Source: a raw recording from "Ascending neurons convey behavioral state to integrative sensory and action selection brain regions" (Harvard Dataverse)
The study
The authors screen ascending neurons, which project from the ventral nerve cord to the brain, in adult female Drosophila. They image the axons by two-photon microscopy while a tethered fly behaves on a spherical treadmill, spontaneously or after CO2 puffs.

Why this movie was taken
The collection has one representative video for each of 50 driver lines; lines label different neurons and are not controls for each other. Here SS44270 split-Gal4 drives OpGCaMP6f (cyan, calcium) and tdTomato (red, activity-independent); whitish means both are bright. Top: side camera, fly facing right, scale unknown. Bottom: simultaneous cross-section of axons in the neck connective, about 0.13 µm/pixel horizontally. White outlines and magenta numbers 0-2 are burned-in axon ROI marks that can hide part of an axon. The movie has 300 frames at 30 frames/s (0-9.97 s), but the two-photon image updates only about 4.3 times/s. No CO2 puff is recorded. The excerpt (seconds 151-161 of a 180 s composite) was picked automatically from fluorescence traces, shrunk and compressed. The image is noisy and not dF/F, so small calcium changes may be masked; black or warped margins are probably padding or motion correction.

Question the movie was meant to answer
Does the fluorescence of these axons vary with what the fly is doing, and if so, with which behaviour?

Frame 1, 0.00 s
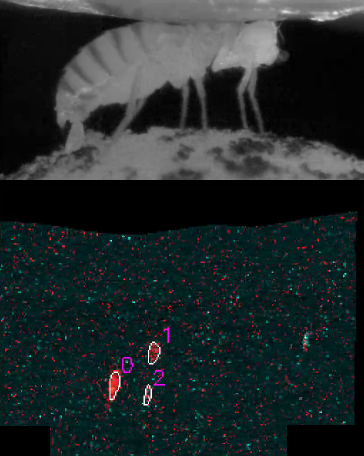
Ascending neurons have cell bodies and dendrites in the ventral nerve cord, the fly's counterpart of the spinal cord, and send axons through the neck connective to the brain. They can inform the brain about limb and body movements or ongoing behaviour. Here the labelled axons are cut in cross-section. When one fires, calcium entering through voltage-gated channels should brighten OpGCaMP6f, whereas tdTomato marks the axon whatever its activity, so a rise in OpGCaMP6f relative to tdTomato suggests firing, while parallel changes in both suggest movement of the tissue. The experiment asks whether such rises accompany a particular behaviour.

At this moment the fly appears to be standing, with its visible legs extended to the ball. Its abdomen is strongly curled down, and a pale, tapering structure bridges the tip and the ball. This is possibly an extruded ovipositor or an emerging egg, but one frame cannot decide, nor show whether the posture is held or moving. Axon 0 carries strong tdTomato and axons 1 and 2 much less, with little OpGCaMP6f above background in any of them, consistent with low calcium. An unoutlined spot on the opposite side shows both markers and may be another axon. This provides a provisional baseline for later frames.

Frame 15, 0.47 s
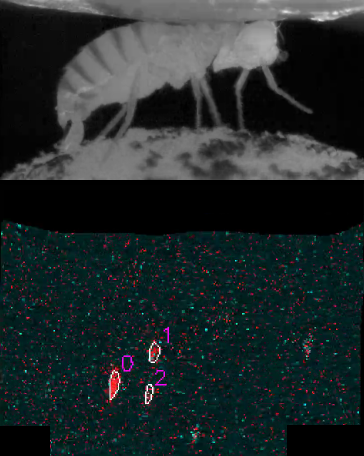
The fly goes from standing to moving its legs while its abdomen stays curled. One foreleg reaches forward, lifts clear of the ball and is back on it by about 0.3 s, while the ball barely turns. By 0.47 s that foreleg is raised forward again, the other has swept backward, and the ball surface has turned toward the tail, as in a forward step. Stance-leg muscles are probably driving the ball, although 0.5 s is too short to identify sustained walking. The pale structure still bridges the abdominal tip and the ball, bending slightly as the ball turns, so it may be attached to the surface or dragged by it.

Axons 0-2 show no clear OpGCaMP6f rise during the first reach, and axon 0 keeps its strong tdTomato. The axon image has not updated since about 0.3 s, so it cannot yet report on the later step. A spot carrying both markers that appeared near the lower edge probably came into view through tissue movement rather than firing.

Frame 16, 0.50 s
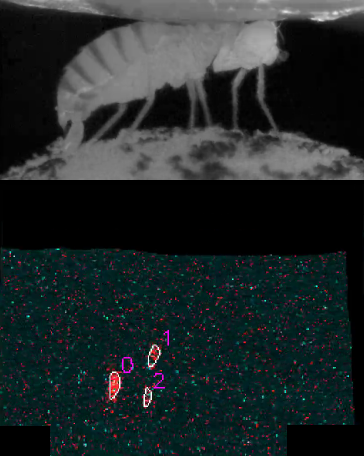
The fly completes a step. The raised foreleg comes down onto the ball within one 33 ms video frame, fast enough for the end of a swing, and a hindleg shifts forward at the same time. The middle legs and the other foreleg move backward with the ball, whose surface again turns toward the tail, so their stance muscles are probably pushing it. Several legs acting together make forward walking more likely than an isolated foreleg reach. The abdomen stays curled and the pale structure still reaches the ball.

The axon image has now updated. Axons 0-2 remain dominated by tdTomato; a few paler specks inside axon 0 could be a slight OpGCaMP6f rise but are within noise for one image. Both unoutlined spots have lost both markers as the tissue outline shifted, which fits movement out of the imaging plane. Calcium signals lag firing, so activity linked to this step could still appear later.

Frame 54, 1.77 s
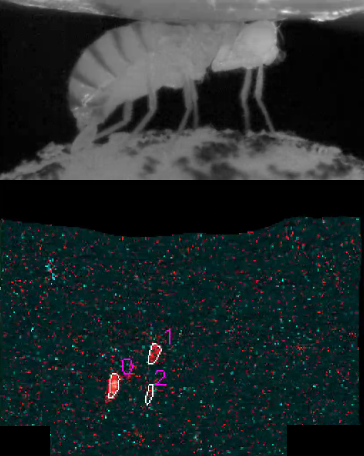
The fly ends its short stepping bout and settles into a stance with a deeper abdominal curl. One foreleg reaches forward again at about 0.63 and 0.80 s and a hindleg is off the ball at 0.70 s, while the ball turns only a little further toward the tail. From about 0.8 s the forelegs stay planted. A middle leg lifts near 1.1 s and lands further back by about 1.2 s, and between about 1.0 and 1.4 s the ball turns slowly back toward the head, by roughly half of what the earlier steps had moved it. The planted legs are probably pulling the body slightly backward over the ball, a postural shift rather than walking.

Over the same half second the abdomen draws forward and under until about 1.4 s, then holds, probably through ventral abdominal muscle contraction. The pale structure tilts because its upper end follows the abdomen more than its lower end, which suggests adhesion or pressing. Egg and ovipositor both remain possible.

Axons 0 and 1 show no sustained OpGCaMP6f rise during this curl; a paler centre in axon 0 from 1.67 s is a single update. Axon 2's tdTomato fades, and unoutlined spots come and go as the tissue shifts, so movement in and out of the imaging plane is likely.

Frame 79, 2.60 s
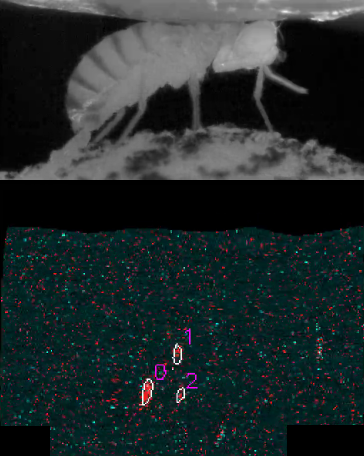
The fly switches from standing to forward walking. It holds its stance until about 2.2 s; by 2.33 s a foreleg reaches forward and the other legs change position. Both forelegs are on the ball at 2.47 s and one is raised again at 2.60 s, while the ball surface keeps moving toward the tail. These repeated swings with continued propulsion probably reflect leg motor circuits in the ventral nerve cord coordinating swing and stance, and support walking better than the earlier brief step did.

The abdomen stays curled. The pale structure looks elongated and egg-shaped at 2.33–2.47 s, but its lower end stays near the abdominal tip as the ball moves on, which weakens the earlier suggestion of adhesion. Egg or ovipositor remains undecided.

Axons 0–2 shift together and change spacing by 2.60 s, so the tissue is probably being displaced as the fly walks. Axon 0 remains dominated by tdTomato, and no axon shows a clear OpGCaMP6f rise at walking onset, although a delayed signal could follow. Unoutlined spots reappear with both markers, again favouring motion.

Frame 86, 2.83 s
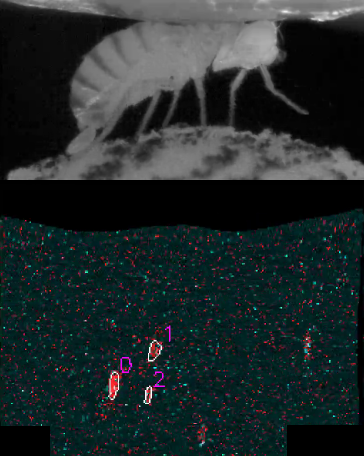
The fly sustains forward walking, with its leg motor circuits alternating swing and stance. A foreleg is extended forward at 2.60, 2.73 and 2.83 s, and both are back on the ball between reaches. The legs are probably taking turns, although they overlap in this view. Middle and hind legs also reposition while the ball surface keeps turning toward the tail, so this is no longer an isolated step.

The pale structure now shows a smooth oval outline joined to the abdominal tip by a narrow neck, and its free end tilts backward. It stays with the abdomen as the ball rolls on, which favours a partly emerged egg held at the genital opening, though an ovipositor is not excluded.

The axon image updates only at 2.83 s, about half a second into walking. Axons 0–2 have moved together, and tdTomato is clearer in axons 1 and 2 without a matching OpGCaMP6f rise. This points to tissue displacement and gives no sign yet of a strong walking response, though noise could hide a small one.

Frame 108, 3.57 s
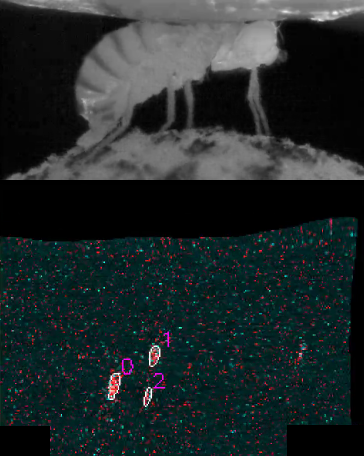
Axons 0 and 1 show a first, modest rise in OpGCaMP6f while the fly walks faster and then stops. At 3.07, 3.30 and 3.53 s axon 1 stays about fourfold above its standing level and axon 0 about two and a half times, while tdTomato changes far less. A rise held over three updates is unlikely to be noise and probably reflects calcium entry, although the axons are clearly displaced at 3.07 s, so a focal change may add to it. Axon 2 shows no clear rise.

The rise appears about 0.8 s after walking began, as the ball turns nearly twice as fast as at the start of the bout. Forelegs swing repeatedly and the middle and hind legs reposition. By about 3.57 s the forelegs come together and propulsion dies away. Over the same period the abdominal tip draws steadily forward, probably as ventral abdominal muscles tighten the curl, so walking speed and abdominal bending cannot yet be separated as partners of the signal.

The oval structure remains clear at the tip, pointing backward, through 3.53 s. At 3.50 s a hindleg swings out behind the tip, and by 3.57 s the hindlegs begin to cover the structure.

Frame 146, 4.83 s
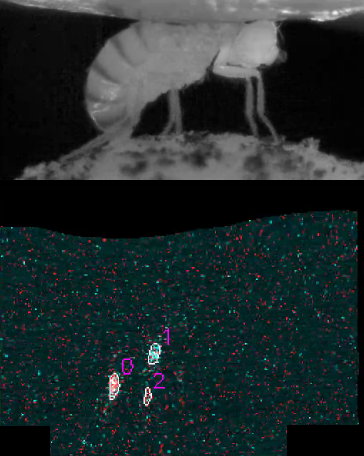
Axons 0 and 1 become strongly active after the fly has stopped walking and bent its abdomen deeply. OpGCaMP6f jumps in axon 0 at 4.00 s, drops back at 4.23 s, then climbs again through 4.70 s. Axon 1, already raised, brightens further and is richest at 4.70 s. Because tdTomato in axon 0 is nearly twice as strong, it looks paler rather than dominated by OpGCaMP6f, but its increase is at least as large. Persistence across four updates while tdTomato falls only modestly favours calcium entry, though the tissue shifts and a focal change could contribute. Axon 2 brightens clearly only at 4.00 s, a single update.

Leg motor circuits are no longer driving a walk. From about 3.6 s the ball rocks, turning toward the head at about 4.0–4.4 s and then back, with little net progress. Forelegs lift singly at 3.70 and 4.20 s. Both hindlegs reach back beneath and behind the abdominal tip and stay there with little movement, which fits bracing or pressing better than rhythmic grooming. The abdomen deepens its curl in two stages, by about 4.0 s and again at 4.6–4.8 s, roughly matching axon 0's two increases. In free flies, downward abdominal bending accompanies ovipositor contact with the substrate (PMC6549446), so a reproductive posture is plausible. Stopping, hindleg position and bending coincide, so the movie cannot say which matters. The oval structure is hidden by the hindlegs.

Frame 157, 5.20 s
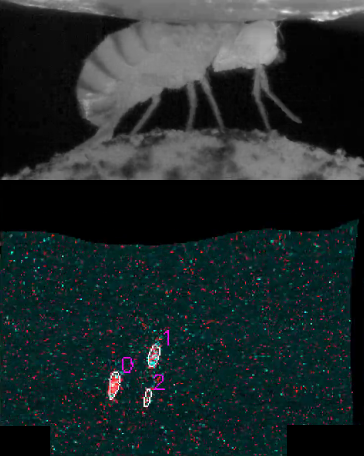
Calcium in axons 0 and 1 peaks and then begins to fall as the fly loosens its curl, brings its hindlegs forward and ends a pause of about 1.5 s. At 4.97 s axon 0 is as rich in OpGCaMP6f as at any time so far and axon 1 is still high. By 5.20 s axon 0 is again dominated by tdTomato and axon 1 shows a mixture, consistent with calcium being cleared after firing drops. The fall rests on one update, and the tissue has shifted again, so a focal change could contribute. Axon 2 remains uninformative.

The abdomen eases backward and upward from about 4.9 s, probably as ventral muscles relax. The hindlegs, held behind the tip until then, come forward to the ball by about 5.1 s. A middle leg flexes at 5.07 s, a foreleg swings at 5.14 s, and the ball then turns rapidly toward the tail. The signal was therefore strong while propulsion was absent and begins to fall as walking restarts, which argues against a simple walking signal. Bending, hindleg bracing and standing still all end within about 0.3 s of each other, so at this imaging rate any of them could be the relevant partner.

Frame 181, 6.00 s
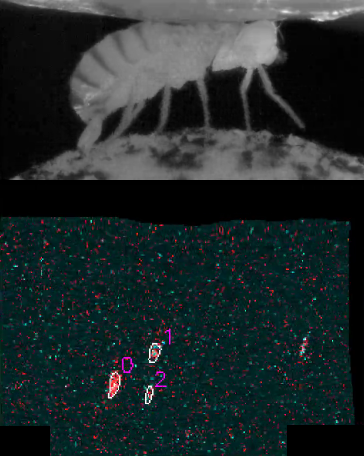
The fly walks vigorously while OpGCaMP6f in axons 0 and 1 stays well below its earlier peak, so active stepping alone does not appear to drive a strong response. The ball turns about twice as fast as in the first walking bout. Leg motor circuits keep cycling: a foreleg is raised at successive moments from 5.34 to 5.74 s, a middle leg is clear of the ball at 5.47 s, and the forelegs are together near the ball at 5.87 s before one reaches forward again by 6.00 s. Axon 0 remains dominated by tdTomato and axon 1 becomes poorer in OpGCaMP6f, supporting the calcium fall suggested earlier, although both stay slightly above their first standing level.

The abdomen loosens its curl until about 5.6 s, its tip moving back and up, probably as ventral muscles relax. Low calcium during this relaxation fits a link with deep abdominal bending, but the pause and the hindleg posture ended at the same time, so one episode cannot establish it. The oval structure reappears at the tip, so it was probably hidden rather than released; egg or ovipositor remains undecided. An unoutlined spot on the opposite side returns with both markers, favouring tissue motion.

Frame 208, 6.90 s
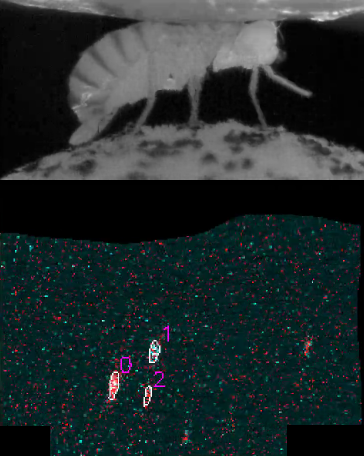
Calcium may be rising again in axon 1, and perhaps weakly in axon 0, as the fly keeps walking with its abdominal curl loosened. Through 6.47 s axon 0 stays dominated by tdTomato and axon 1 is poor in OpGCaMP6f. Paler specks appear in axon 0 by 6.60 s, and at 6.90 s axon 1 turns rich in OpGCaMP6f. That rests on one noisy update with the tissue shifted again, so a focal change remains possible; axon 2 shows no clear rise.

Leg motor circuits keep cycling: a foreleg is high at 6.30 s, near the ball at 6.47 s, level with the head at 6.60 s and lowering by 6.74 s, while the ball keeps turning. The oval structure stays at the abdominal tip and its free end tilts backward, probably as it drags on the ball or the tip reorients. With no renewed deep bend, a sustained rise would weaken my abdominal-curl explanation, leaving tip or ovipositor movement, or intermittent coupling to walking, as alternatives.

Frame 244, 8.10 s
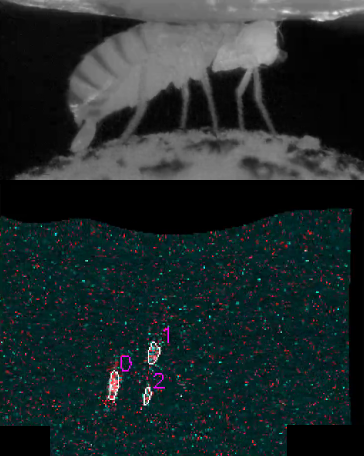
The small calcium rise in axons 0 and 1 decays, and another begins, while the fly walks with its abdomen uncurled. OpGCaMP6f in both axons is lower at 7.10 s than at 6.90 s, stays intermediate at 7.30 s, and is low by 7.50–7.73 s, while tdTomato changes little. A decline over several updates looks like calcium clearing after a brief bout of firing, so the rise seen at 6.80–6.90 s was probably real, though small. Both axons turn paler again in the update shown at 8.10 s.

Leg motor circuits keep cycling: the forelegs meet at 7.10 s and spread by 7.30 s, and a middle leg is clear of the ball at 7.50 and 7.90 s but planted at 7.70 and 8.10 s. The ball stalls for about 0.2 s near 7.4–7.6 s, then turns toward the tail again. These small changes come during walking without a deeper curl, so bending is not required for every rise. Yet calcium falls again while stepping continues, so any coupling to walking is intermittent.

The oval structure remains joined to the abdominal tip by a narrow neck and swings to point more downward, so it is still held there, egg or ovipositor.

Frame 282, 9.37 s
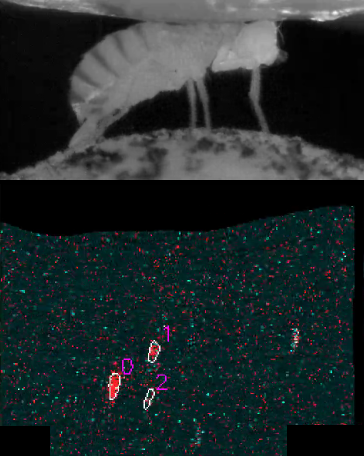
Axons 0 and 1 complete another calcium rise, weaker and shorter than the one during the deep bend, and it ends while the fly is still walking. The pale signal in the update shown at 8.10 s was probably its start: both axons are richest in OpGCaMP6f at about 8.2–8.3 s, decline through 8.43 and 8.67 s, and tdTomato dominates both from 8.90 s. A rise and graded fall across updates, with tdTomato nearly steady, favours calcium entry followed by clearance, although a focal shift could contribute. Axon 2 stays uninformative.

The fly walks briskly until about 9.0 s, so stepping accompanies both high and low calcium. Forward propulsion then stops: the ball turns slightly toward the head between about 9.05 and 9.35 s even though a foreleg still swings high at 9.17 s, and neither axon responds. The abdomen does not bend deeply again, which weakens the abdominal-curl explanation, at least as a requirement. The halt without a rise also shows that merely stopping is not enough. Smaller abdominal or ovipositor movements, or an unseen internal state, remain possible. The oval structure stays at the tip until a hindleg obscures it at 9.37 s.

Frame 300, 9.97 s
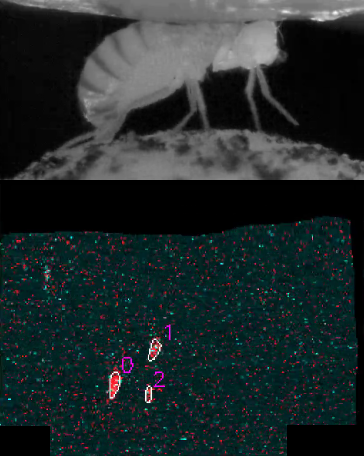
The fly makes one more small forward movement and then stands, with its abdomen drawing forward and under again and its hindlegs reaching behind the tip, while axons 0 and 1 show no clear new calcium rise. The ball, halted since about 9.0 s, turns toward the tail at about 9.4–9.7 s and then barely moves. A hindleg swings out behind the abdominal tip at 9.47 s, and by the end the hindlegs extend back beneath and past it. A middle leg flexes, then a foreleg reaches forward at 9.97 s. Ventral abdominal muscles probably produce the renewed curl, which is shallower than the deepest earlier bend. The oval structure cannot be separated from the hindlegs.

This resembles the start of the earlier pause at 3.5–3.6 s, but OpGCaMP6f is low at 9.60 s and only slightly higher at 9.87 s. In the earlier episode the strong signal came about half a second after the hindleg swing, so the excerpt ends too soon to tell whether it repeats. tdTomato returns in axon 2 as the tissue shifts, favouring motion.

Across this excerpt axons 0 and 1 brightened together, most strongly while the fly stood in deep abdominal flexion and more weakly during parts of walking. Simple encoding of stepping is unlikely, and the behavioural link remains unresolved.

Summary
Ascending neurons carry signals from the ventral nerve cord to the brain. Calcium entry during firing should raise OpGCaMP6f relative to tdTomato, so a changed ratio is better evidence of activity than either marker alone. The fly first stood with its abdomen curled, apart from brief stepping at about 0.3–0.8 s, and axons 0 and 1 stayed low. Leg motor circuits drove forward walking from about 2.3 to 3.6 s; both axons rose modestly from 3.07 s. The fly then stopped for about 1.5 s, bent its abdomen deeply and held its hindlegs behind the tip. OpGCaMP6f became strongest in this pause, from 4.00 to about 4.95 s, and fell from 5.20 s as the abdomen relaxed and fast walking began. Two smaller rises followed during walking, at about 6.8–7.3 s and 8.0–8.7 s. Propulsion stopped near 9.0 s. By 9.97 s the abdomen had curled and the hindlegs reached back again, without a clear rise yet. Axon 2 remained uninformative as the tissue shifted.

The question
This movie answers partly. Fluorescence in axons 0 and 1 varies together and well beyond the noise, while tdTomato changes much less, but its behavioural partner is unresolved. Walking alone is a poor match: the strongest signal came when the fly was not propelling the ball, and both axons were much lower during the fast stepping at 5.4–6.5 s. Across the excerpt OpGCaMP6f follows abdominal curl (correlation about 0.7) better than ball speed (0.2 or less). However, the curl at 1.2–1.9 s brought no rise, the small rises during walking came without a deeper bend, and the final curl came too late to judge. Deep bending, standing still and the hindleg posture all coincided in the one strong episode, so they cannot be separated. A halt at 9.0–9.4 s without a deep bend brought no rise, so stopping alone is not enough. Slow imaging, calcium lag and possible focal shifts prevent a firm assignment.

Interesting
First, the strong signal came in two steps in axon 0, at 4.00 s and at 4.70–4.95 s, roughly when the abdomen deepened its curl. These neurons might report abdominal bending or the command for it, but hindlegs pressed behind the tip are a rival cause; moonwalker ascending neurons, for example, were active when flies pushed their limbs down (PMC6197219). Confidence is low, with one episode. Faster imaging with abdomen and leg tracking, and comparing passive with voluntary bending, would test this.

Second, the fly walked with an oval structure held at the abdominal tip, seen at 6.90 s. It could be a partly emerged egg or an extruded ovipositor, so an egg-laying state might influence these axons. Flies in two other excerpts of the collection showed no such structure in the moments examined. I am confident that it persisted, but not of its identity. Close-up imaging, and comparing virgin with mated or egg-laying females, would help.

Third, axons 0 and 1 rose and fell together (correlation about 0.9), although axon 0 looks less responsive because its tdTomato is brighter. They probably share input or belong to similar cells. Confidence is moderate, because common tissue motion could add to the match. Volumetric ratio imaging and tracing their inputs would test this.

